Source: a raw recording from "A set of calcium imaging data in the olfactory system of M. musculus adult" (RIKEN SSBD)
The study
The archive holds in vivo two-photon GCaMP imaging of sensory neuron cell bodies, their axon terminals in olfactory bulb glomeruli, and mitral/tufted cell dendrites and cell bodies. It was collected to compare activity during nasal airflow (natural breathing, artificial sniffing or continuous flow) and during odors at several dilutions.

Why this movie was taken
It is one of several narrow-strip recordings labelled running wheel, scanned fast enough to follow single sniff cycles. The mouse expresses GCaMP6f (Thy1 line; brighter when calcium rises) in mitral/tufted cells; that these are dendrites in glomeruli is inferred. Awake natural breathing is inferred from the file name, although the archive title says artificial sniffing. No odor is listed and sniff times are unknown. Both panels show the same 509 x 24 µm strip (0.66 µm per pixel, enlarged 3x). Top: fluorescence in gray, lightly smoothed. Bottom: dF/F against the mean of the whole movie, 5 µm blur: black no change, red +30%, yellow +80%, white +150% or more, blue -25%, cyan -50%. Frames are 0.035 s apart, covering 60.0 to 75.0 s of a 480 s recording. Motion and bleaching are uncorrected and detector offset is not subtracted, so movement can mimic signal and dF/F may be underestimated.

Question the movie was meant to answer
Does mitral/tufted calcium signal change over time without a listed odor, and if so, where along the strip and with what timing?

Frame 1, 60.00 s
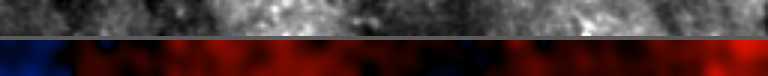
Mitral and tufted cells, the output neurons of the olfactory bulb, each send an apical dendrite into a glomerulus, where the tuft receives glutamate from sensory axons that express one odorant receptor type. Periglomerular and short axon cells, which are unlabelled here, shape that input by inhibition. Inhaled air can drive the system even without added odor: in other work sensory and mitral/tufted activity locks to the sniff cycle without odor, partly through mechanical sensitivity, and awake mice sniff at 2 to 12 Hz [PMC7378796]. GCaMP6f reports the resulting dendritic calcium; its half-decay averages about 0.14 s in cortex of Thy1-GCaMP6f mice [PMC4177405], so rapid sniffs should be damped rather than erased. The recording asks whether neighbouring glomeruli share one rhythm or follow separate ones.

The dendrites are already unevenly active relative to their own averages. Two bright, mottled territories, each roughly 105 µm wide and separated by dimmer neuropil, could be glomeruli somewhat larger than the 78 µm median [PMC12686850], although resting brightness also reflects how much indicator and dendrite each contains. Calcium is modestly above the movie mean in most of the strip, averaging about +16% at one end with local peaks near +30%, while the opposite end sits slightly below. The strip is probably caught partway through ongoing activity, but one frame cannot separate a sniff response from slow drift, bleaching or tissue movement.

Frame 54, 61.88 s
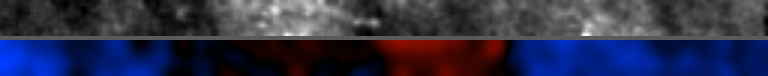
Mitral/tufted dendrites carry a fast shared ripple on top of slower changes that differ between glomerular territories. Between about 60.5 and 61.1 s the two bright territories and both ends rise and dip together about every 0.18 s, by a few percent up to about 15%, which is a plausible pace for awake sniffing, though no sniff record confirms it. More slowly, the opening elevation fades across most of the strip by 60.64 s. The second bright territory stands out at about +20 to +25% from 60.89 to 61.06 s, returns near its mean by 61.24 s, and is now about 14% low. A dimmer patch nearer the low-calcium end is raised at 61.24 s and about 15% low by 61.56 s. Now the dim zone between the two bright territories is raised by about 10%, with an abrupt edge at the second.

That zone is about 80 µm wide and changes as a unit, so it may be a weakly labelled glomerulus rather than the intervening neuropil I suggested. Receptor-specific input and local inhibition could set each territory's slow course. The paired bright spots between territories stay within about a micrometre, arguing against large sideways movement, though not by itself against focus changes.

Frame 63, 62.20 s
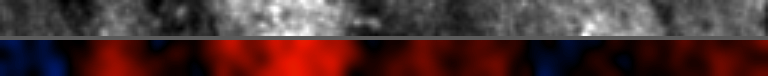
Mitral/tufted dendrites along most of the strip gain calcium together, which points to a shared drive with glomerulus-specific strength. The dim zone's elevation fades to near its mean by 61.99 s, when nearly the whole strip is at or below average. A smaller step comes first: by 62.06 s the patch near the low-calcium end and the first bright territory have regained about 10 to 13%, and the second bright territory and far end about 8%. Then, from 62.13 to 62.20 s, all six territories climb at once. The first bright territory gains most, from its mean to about +20% on average, while the others gain 10 to 15%. The second bright territory and the low-calcium end start lower, so they reach only their mean or slightly below.

My earlier emphasis on slow differences was incomplete: a strong common component is present too. An inhalation exciting many glomeruli at once is a plausible cause, with receptor input and local inhibition setting each amplitude, but no sniff record confirms it. Stable texture and little change around the paired spots argue against sideways movement or a uniform brightness shift; a focus change remains possible.

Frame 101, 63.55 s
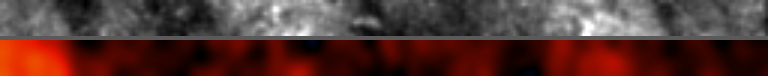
The dendrites at the low-calcium end become the most active in the strip, and they do so as a train of brief calcium rises rather than one sustained plateau. The first bright territory stays elevated until 62.66 s, but the patch near that end has already dropped to or below its mean. By 62.87 s nearly the whole strip is at or below average, probably a lull between bursts.

The end territory crosses its mean by 62.30 s, reaches about +15% at 62.6 s, and dips back to its mean by 62.91 s. It then jumps about 27% within 0.07 s and repeats such rises at about 62.98, 63.19, 63.37 and 63.55 s, peaking at +25 to +36% and falling to about +10% between the last ones. The first bright territory ripples in step at smaller amplitude, so the end territory seems to answer the same roughly 5.5 Hz beat with a higher gain. Repeated sniffs are a plausible source, though stepping on the wheel could have a similar pace. Other glomeruli join by turns, the patch near +17% at 63.26 s and the dim zone near +14% at 63.40 s, before the second bright territory rises at 63.55 s. The end signal stops at the dark gap, as expected for one glomerulus cut by the field edge, and the paired spots stay in place, so tissue movement is an unlikely sole cause.

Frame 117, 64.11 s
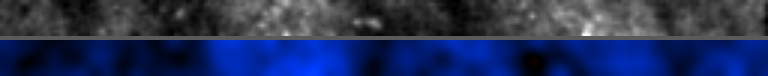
Two neighbouring glomerular territories peak in succession, then mitral/tufted calcium falls along the whole strip. The end territory, highest at 63.55 s, still pulses between about +15 and +35% as the patch beside it climbs from near +10% to a peak of about +43% at 63.76 s. The dark gap between them remains lower, so these are probably two glomeruli with different response timing rather than one spreading signal. Receptor-specific input or local inhibition could set the lag.

The dim zone falls below its mean before the rest, by 63.94 s. The others follow within about 0.2 s, and the first bright territory drops furthest, to about -18% on average. The fast shared beat continues at 63.55, 63.72 and 63.90 s, then no upstroke arrives for more than 0.2 s while calcium decays, so a longer pause between inputs could explain the lull; inhibition is also possible. The patch loses half its peak in about 0.16 s, a normal pace for GCaMP6f. The paired spots keep their place and contrast, arguing against sideways movement or defocus as the main cause. Lulls at 61.99, 62.87 and 64.11 s are unevenly spaced by about 1 s, several times slower than the fast beat.

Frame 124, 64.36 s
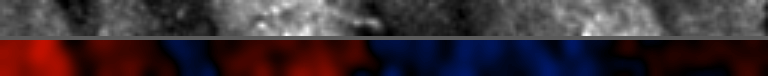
Mitral/tufted dendrites leave the lull in a new burst that recruits some glomeruli much more than others. A first, partial step by 64.18 s brings the end territory and the patch beside it slightly above their means and the dim zone close to its own, but it goes no further. The two bright territories stay about 12% low until 64.29 s.

Within the next 0.07 s, the first bright territory gains about 20%, from -12% to +8%, and the end territory about 17%, reaching +19%. The second bright territory gains less and ends just under its mean, the far end rises slightly above, and the dim zone does not move. The speed and breadth resemble the 62.13 s onset and suit synchronous firing reported by GCaMP6f. The two steps lie about 0.18 s apart, the spacing of the fast beat seen earlier, so this may be the second cycle after a pause.

A new inhalation is plausible, though untested. The dim zone joined the 62.20 s rise but not this one, so its input or local inhibition probably varies between bursts. The paired spots stay in place, and such uneven recovery argues against uniform brightening.

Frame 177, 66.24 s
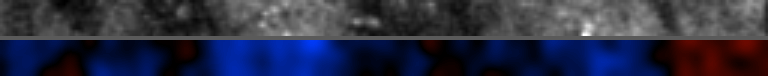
Mitral/tufted dendrites pass through a broad, modest rise and then staggered glomerular activity before a shallow lull that spares the far end. At about 64.6 s all six territories are raised together by roughly 5 to 20%. The end territory stays the most persistently active, pulsing between near its mean and about +20% through 65.92 s, so its drive outlasts that of its neighbours. The patch beside it fires a separate burst, peaking near +32% at 65.21 s and back near +10% by 65.39 s, while the first bright territory only hovers around its mean by 65.60 s. At 65.92 s nearly the whole strip is modestly raised, and the far end leads at about +23%. By 66.24 s most territories are below average, with the first bright one near -14%, yet the far end remains about +8%.

Shared input probably weakened while the far end, starting from the highest level, decayed more slowly or kept some drive of its own. A fall over about 0.3 s suits GCaMP6f decay. The far end's persistence argues against uniform dimming. This lull comes about 2 s after the last broad one, weakening the roughly 1 s spacing I noted.

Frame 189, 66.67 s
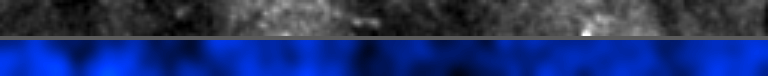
Mitral/tufted dendrites make a weak, patchy recovery and then fall into a deep lull that now includes the far end. The end territory rises from below its mean to about +9% by 66.31 s and pulses there again at 66.45 s. The first bright territory recovers to near its mean, while the second and the patch stay slightly low. A brief input that excited only some glomeruli effectively is plausible.

The far end keeps sliding, from about +8% at 66.24 s to +4% by 66.45 s, so its earlier advantage looks like slow decay or waning drive rather than a held response. From 66.45 s calcium then falls in most territories for about 0.25 s, longer than one cycle of the fast beat, and the end territory, patch, both bright territories and far end all reach about -18 to -21%. A pause in shared drive would produce this with ordinary GCaMP6f decay; inhibition is possible too. The dim zone falls less, to about -10%. The paired spots keep their place and contrast, arguing against uniform dimming and making defocus an unlikely main cause. This lull comes about 0.45 s after the shallow one at 66.24 s, so the spacing of lulls is not fixed.

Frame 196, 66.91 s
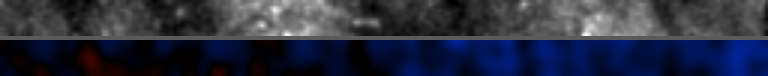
Mitral/tufted dendrites come out of the lull in two small steps, and the glomeruli at the original low-calcium end of the strip regain calcium slightly before those toward the far end. Most territories stay near -20% through 66.70 s. A first shared step of about 5 to 13% follows within 0.07 s, and by 66.81 s the first bright territory and the patch near the end territory are within 10% of their means. The patch reaches its mean by 66.88 s and the end territory jumps to its own at 66.91 s. The second bright territory and far end remain about 8 to 9% low. The dim zone is about 7% low, but it had fallen only about half as far as the rest.

A calcium rise needs new entry, so firing probably resumed, though more weakly than in the 64.36 s burst. The two steps, about 0.15 to 0.2 s apart, fit the fast shared beat. Different receptor tuning or inhibition could explain the uneven result. The far end resisted the shallow lull at 66.24 s yet lags now, so its advantage was temporary. The paired spots stay fixed, but recovery graded along the strip does not exclude a small tilt in focus.

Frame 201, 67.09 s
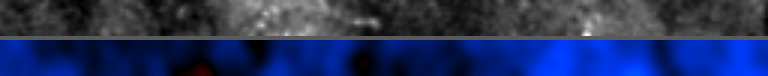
Mitral/tufted dendrites complete a weak, lopsided burst and slide into another lull, with the far half of the strip dropping out first. The patch near the end territory climbs to about +9% by 66.99 s, while the end and first bright territories reach only about their means at 66.95 s. The second bright territory and far end never regain their means. They start falling by 66.99 s and reach about -20%, whereas the patch stays slightly raised until 67.02 s and is about 7% low by 67.09 s.

The input was probably effective in only some glomeruli, and its loss, perhaps with local inhibition, is now letting calcium decay. Dips near 66.24 and 66.70 s were about half a second apart and calcium is falling again, so breathing may have slowed for a few cycles, since head-fixed awake mice also breathe at about 1 to 3 Hz [PMC3610170]. Two intervals prove little. The fast shared ripple is smaller here than before, which would fit. The paired spots stay fixed near their mean, arguing against uniform dimming, though a slight tilt in focus could exaggerate the far-end fall.

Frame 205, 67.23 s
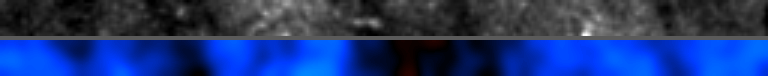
Mitral/tufted dendrites on both sides of the dim zone sink deeper into the lull, while the dim zone alone returns to about its mean. The end territory, patch and first bright territory fall steadily from about -10% to between -20 and -26%, joining the second bright territory and far end, which reach about -25 to -28%. The dim zone instead recovers from about -8% to its mean by 67.16 s, with small parts slightly above, and stays within a few percent of it.

Shared drive probably faded while this zone received its own weak receptor-specific input, was released from local inhibition, or simply depends less on the common drive; unsubtracted detector offset could also mute its dips. It behaves as one unit with sharp borders at the paired spots and at the second bright territory, which supports a single weakly labelled glomerulus. The paired spots keep their contrast while territories on both sides lose a quarter of their signal, so neither uniform dimming nor defocus explains the lull well. The fall lasts almost 0.3 s with no upstroke, and this trough follows the last by about 0.5 s.

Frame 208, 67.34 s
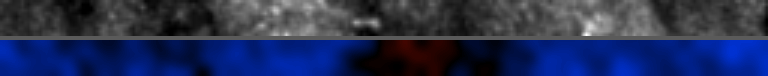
Mitral/tufted dendrites begin to leave the lull together on both sides of the dim zone, so shared drive is probably returning. Between 67.27 and 67.34 s the end territory, patch, both bright territories and far end all gain about 8 to 12%, ending at about -10 to -15%, with no territory clearly leading. Rising calcium needs new entry, which suits resumed firing in many glomeruli, perhaps at the start of an inhalation. The step is as fast as the 62.13 and 64.29 s onsets and only slightly smaller in most territories, but it starts from a deeper trough, so it leaves them all below their means. The fixed paired spots keep their contrast, which makes a return to focus a less likely explanation.

The dim zone stays near its mean, dipping slightly at 67.30 s and ending about level, a little higher on the side near the paired spots. Such small fluctuation in a weakly labelled region makes the separate drive I proposed at 67.23 s uncertain.

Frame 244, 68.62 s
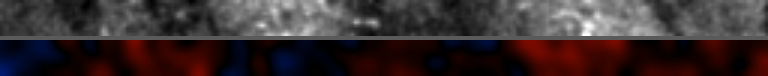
Mitral/tufted dendrites climb out of the lull over more than half a second, and different glomeruli peak in turn. The end territory touches its mean at 67.52 s but is back around -12% through 67.77 s, while the patch beside it is already slightly raised. The far end recovers first among the others, reaching about +19% by 68.05 s. The patch then ramps from about +10% to +30% at 68.19 to 68.23 s, with a local peak near +40%. The first bright territory, raised since 67.87 s, is highest at 68.37 s, near +23%, and the second, low until about 68.2 s, reaches +12% at 68.51 to 68.55 s, before the first is back at its mean now.

Receptor-specific input and local inhibition probably set this order on top of a returning shared drive, and small steps shared between territories every 0.15 to 0.18 s suggest that several sniffs, each recruiting a different mix of glomeruli, built it up. The patch's fall to +8% by 68.40 s fits GCaMP6f decay after a short burst.

The end territory does not join the patch's burst, which supports two separate glomeruli and shows that their 63.7 s succession was not a fixed sequence. The paired spots stay put, and such staggered peaks are hard to explain by one focus shift.

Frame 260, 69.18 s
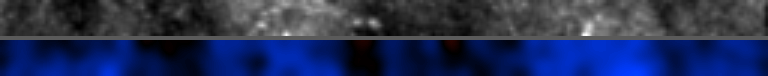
Mitral/tufted dendrites stay weakly active, with different glomeruli leading in turn, until calcium falls along nearly the whole strip. Most territories are slightly raised near 68.7 s, the dim zone and far end leading at about +11 to +13%. By 68.90 s the end territory climbs from near its mean to about +15% and the second bright territory reaches about +10%, while the patch beside the end territory is slightly low. The end territory follows the patch's burst by 0.7 s, reversing their 63.7 s order, so their drive probably varies independently.

The end territory stays raised near +11% through 69.08 s as the others slip to or below their means. By 69.18 s it has dropped to about -10%, and the second bright territory to about -18%. No upstroke of the fast beat arrives between about 69.04 s and the end of this fall, so shared drive probably paused, possibly with inhibition. The pace is compatible with GCaMP6f's half-decay, and the paired spots keep full contrast, so defocus is not needed to explain it. No comparably broad, deep lull appears between 68.62 and 69.08 s, so the half-second spacing seen near 66 to 67 s did not continue.

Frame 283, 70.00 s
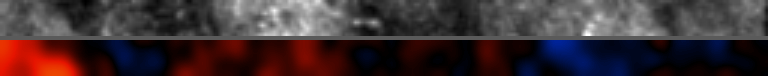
The mitral/tufted dendrites of the end territory build up calcium largely on their own, in repeated brief steps, until a shared burst at 69.89 s brings other glomeruli in. The end territory touches its mean at 69.33 s, slips back to about -8%, then rises in pulses of about +11% at 69.54 s and +17% at 69.72 s, falling nearly to its mean between them. Its rise stops at the dark gap, and the patch beyond stays about 15 to 18% low through 69.82 s. This repeats the pulsed pattern at about 63 to 63.5 s, so this glomerulus probably responds to the fast shared beat with a gain that waxes and wanes. Repeated bursts reported by GCaMP6f, barely summing between pulses, would look like this. The active glomerulus could also inhibit its neighbour through short axon cells, but nothing here tests that.

Between 69.82 and 69.89 s the end territory jumps about 28%, the first bright territory 19%, the patch 13% and the dim zone and second bright territory about 9% each, one of the fastest shared rises so far. By 70.00 s the end territory is near +27%, the first bright about +8%, and the second still slightly low. Because low calcium elsewhere outlasted the 69.18 s fall by over 0.5 s, a momentary movement is an unlikely sole cause of that lull.

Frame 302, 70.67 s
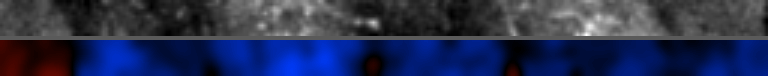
Mitral/tufted dendrites briefly share a weak drive, then glomeruli drop out in sequence, leaving the end territory as the only one still above its mean. The dim zone falls first, to about -6% by 70.18 s and -9% by 70.57 s, while territories on both sides stay slightly raised. It also led the 63.94 s fall, so its drive may be shorter or its local inhibition earlier, though two cases are few. The patch beside the end territory and the first bright territory follow by 70.46 s. The second bright territory and far end, late to recover, are raised to about +9% near 70.4 to 70.5 s and reach their means only at 70.57 s.

The end territory is the most active throughout, swinging between about +25 and +40% roughly every 0.15 s until 70.4 s, then falling to about +5% by 70.64 s. Such swings fit repeated bursts on the fast shared beat, now near 6 to 7 cycles per second. The final broad drop, to about -16% in the first bright territory, takes about 0.15 s, a pace GCaMP6f decay could produce once firing pauses. The paired spots stay bright, arguing against uniform dimming, and a curved process standing out at the edge of the second bright territory may simply be less masked as surrounding dendrites quieten.

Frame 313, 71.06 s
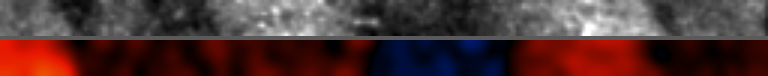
Mitral/tufted dendrites in many glomeruli come out of the lull in a shared burst that the dim zone does not join. Calcium recovers slowly and unevenly at first: the second bright territory nears its mean by 70.74 s and is about +9% at 70.92 s, but the first stays about 8 to 16% low through 70.99 s. Within the next 0.07 s the end and first bright territories each gain nearly 20%, the second reaches about +17%, and the patch and far end rise slightly above their means. This near-synchronous step suits a new inhalation, though that is untested.

The dim zone rises to about +8% at 70.85 to 70.89 s, then falls just below its mean and misses the burst, much as at 64.36 s. Local inhibition or weak receptor input could exclude it.

The end territory pulses at 70.74, 70.92 and 71.06 s, each time reaching about +24 to +31% and falling to about +13% in between. These are beats of the 5 to 7 Hz rhythm that the bright territories and far end share at smaller amplitude. Their decay is compatible with GCaMP6f's half-decay of about 0.14 s [PMC4177405], and the tissue shows no matching displacement, so rhythmic input, plausibly sniffing, explains them better than noise or movement.

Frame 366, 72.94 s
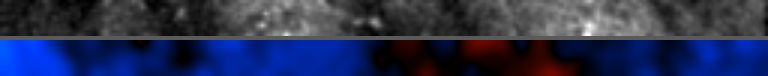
Mitral/tufted dendrites hand activity from one glomerulus to the next, then settle into a lull in which the end territory, long the most persistent, becomes the quietest. After the second bright territory's 71.06 s peak, the patch and first bright territory are highest at 71.21 s, at about +22 and +16%, and the dim zone alone then jumps to about +32% at 71.42 s while the second bright territory drops to its mean. The dim zone peaks about 0.36 s after the shared burst it missed, or two fast beats, so it was probably driven by a later sniff or released from inhibition. It loses half its peak in about 0.14 s, as GCaMP6f should after a brief burst.

Most territories are modestly raised at 71.70 s, and the first bright one reaches +19% at 71.81 s. By 71.99 s the end territory, patch and dim zone are below average, yet the far end holds near +15%; the patch then peaks alone at about +25% at 72.38 s, so their drives remain partly independent.

At 72.62 s most of the strip is low, but only the end territory is deeply so: it falls to about -29% by 72.91 s, probably because its strong drive has paused. Meanwhile the dim zone returns to its mean. The paired spots stay put, and these opposing changes argue against uniform dimming.

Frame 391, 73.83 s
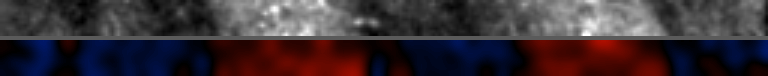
The mitral/tufted dendrites stay in the lull for most of this interval, then a shared burst ends it, strongest in the end territory and the two bright territories. Calcium recovers partly at first: both bright territories are slightly above their means by about 73.16 s and the far end reaches its mean by 73.40 s, while the second bright territory slips to about -9%. By 73.58 s the end territory is near -31%, the first bright territory -24%, and the second and far end about -20%, one of the deepest lulls so far, so the early drive was weak or brief.

The second bright territory recovers first, regaining its mean by 73.76 s while the first is still about 14% low. Then, within 0.07 s, the first bright and end territories jump by over 20%, the far end by 14%, and the patch and dim zone by about 10%. Both bright territories reach about +10% and the end territory about -4%, so it was quiet but still recruitable. A new inhalation is plausible, though untested. The patch and dim zone remain slightly low but gain calcium too, so they are weakly driven rather than left out. The fixed paired spots keep their contrast, arguing against uniform brightening or simple refocusing.

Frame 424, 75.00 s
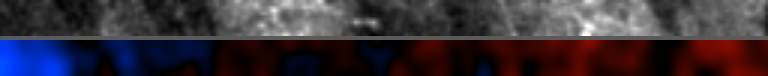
Mitral/tufted dendrites complete the shared burst, and activity then withdraws from the original low-calcium end toward the far end. The first bright territory peaks near +21% at 73.94 s, and by 74.04 s nearly the whole strip is raised, the second bright territory and far end most at about +15 to +19%. The dim zone joins near +14%, so it was late or weakly driven at 73.83 s rather than excluded.

The end territory only reaches its mean, then falls to about -10% by 74.22 s and -25% by 74.61 s. The patch and first bright territory follow to about -15%, while the second territory and far end stay near or above their means. From 74.89 s most glomeruli gain about 6 to 11% together, but the end territory does not and is about 20% low at 75.00 s.

Its strong drive has probably lapsed, leaving shared input insufficient to lift it. The paired spots stay fixed, but a gradient along the strip and the re-emerging curved process leave a tilted focus possible. Overall, without added odor these glomeruli share a 5 to 6 Hz rhythm of small calcium rises, plausibly sniff-driven, with slower bursts, lulls and changes in gain that differ between glomeruli; without a sniff record the locking remains untested.

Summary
Mitral and tufted cells receive sensory axon input through dendritic tufts in glomeruli, where local interneurons shape it; GCaMP6f reports the resulting dendritic calcium. Without listed odor, these dendrites shared a fast rhythm of small calcium rises, about one every 0.18 s (5 to 6 Hz), nearly in phase in the end, both bright and far territories, smaller in the patch and weak in the dim zone. Slower changes rode on it. Many territories rose together within about 0.07 s at 62.13 to 62.20, 64.29 to 64.36, 69.82 to 69.89, 70.99 to 71.06 and 73.76 to 73.83 s, with unequal gains. Broad lulls came near 61.99, 64.11, 66.70, 67.23, 69.22 and 73.6 s, at irregular intervals, most after calcium had fallen for about 0.2 to 0.3 s without an upstroke.

Individual glomeruli also peaked separately: the patch at 63.76, 65.21, 68.2 and 72.38 s, the dim zone at 71.42 s. The end territory pulsed at high gain near 63 to 63.6 and 69.9 to 71.2 s, then became the quietest after 72.5 s. The dim zone, first read as neuropil, behaves as one weakly labelled glomerulus about 80 µm wide.

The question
The movie answers the question largely. Fluorescence clearly changes without listed odor, with territory averages from about -31% to +43%, and differs by territory: the end territory leads at 63.55 and 70.00 s, the dim zone alone stays near its mean at 67.23 s, and the far end is raised while the end territory is low at 75.00 s. Two time scales coexist, the fast shared rhythm and irregular bursts or lulls lasting 0.3 s to over a second. Three other running-wheel recordings of the set show a similar rhythm at 5.5 to 6 Hz. In other work awake mice sniff at 2 to 12 Hz and these cells lock to it without odor [PMC7378796], so sniffing is the likely source, but without sniff times the movie cannot prove it, and stepping on the wheel is an alternative. Sideways tissue shifts stayed within about a micrometre and did not follow the rhythm, and the paired spots kept their contrast during lulls, so movement or defocus is unlikely to be the main cause. Small tilted focus shifts and ambient odor are not excluded.

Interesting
1. Glomeruli share the fast rhythm but with different and changing gain. The end territory's pulses are more than twice as large when its calcium is high as when it is low, so its apparently independent activity may be a changing response to common input, set by ambient odor, airflow sensitivity, inhibition or brain state. Confident of the rhythm, moderately sure of its sniff origin. Test: record sniffing and running with filtered air, then block the nostril.

2. The dim zone takes least part in the shared rhythm, misses the 64.36 and 71.06 s bursts, and peaks alone at 71.42 s. Inhibition, later-arriving receptor input or drive by a different sniff could explain it. Low confidence: its signal is weak, and it joined the 62.20 s and 74.0 s bursts. Test: align many sniffs, image sensory axon terminals alongside the dendrites, and block local inhibition.

3. The end territory and its neighbouring patch reverse order, with the end territory first near 63.55 to 63.76 s and the patch first at 68.2 to 68.9 s. This suggests partly independent drives rather than spread. Moderately sure. Test: compute lagged correlations over all 480 s, with a calcium-insensitive fluorophore to detect focus shifts.

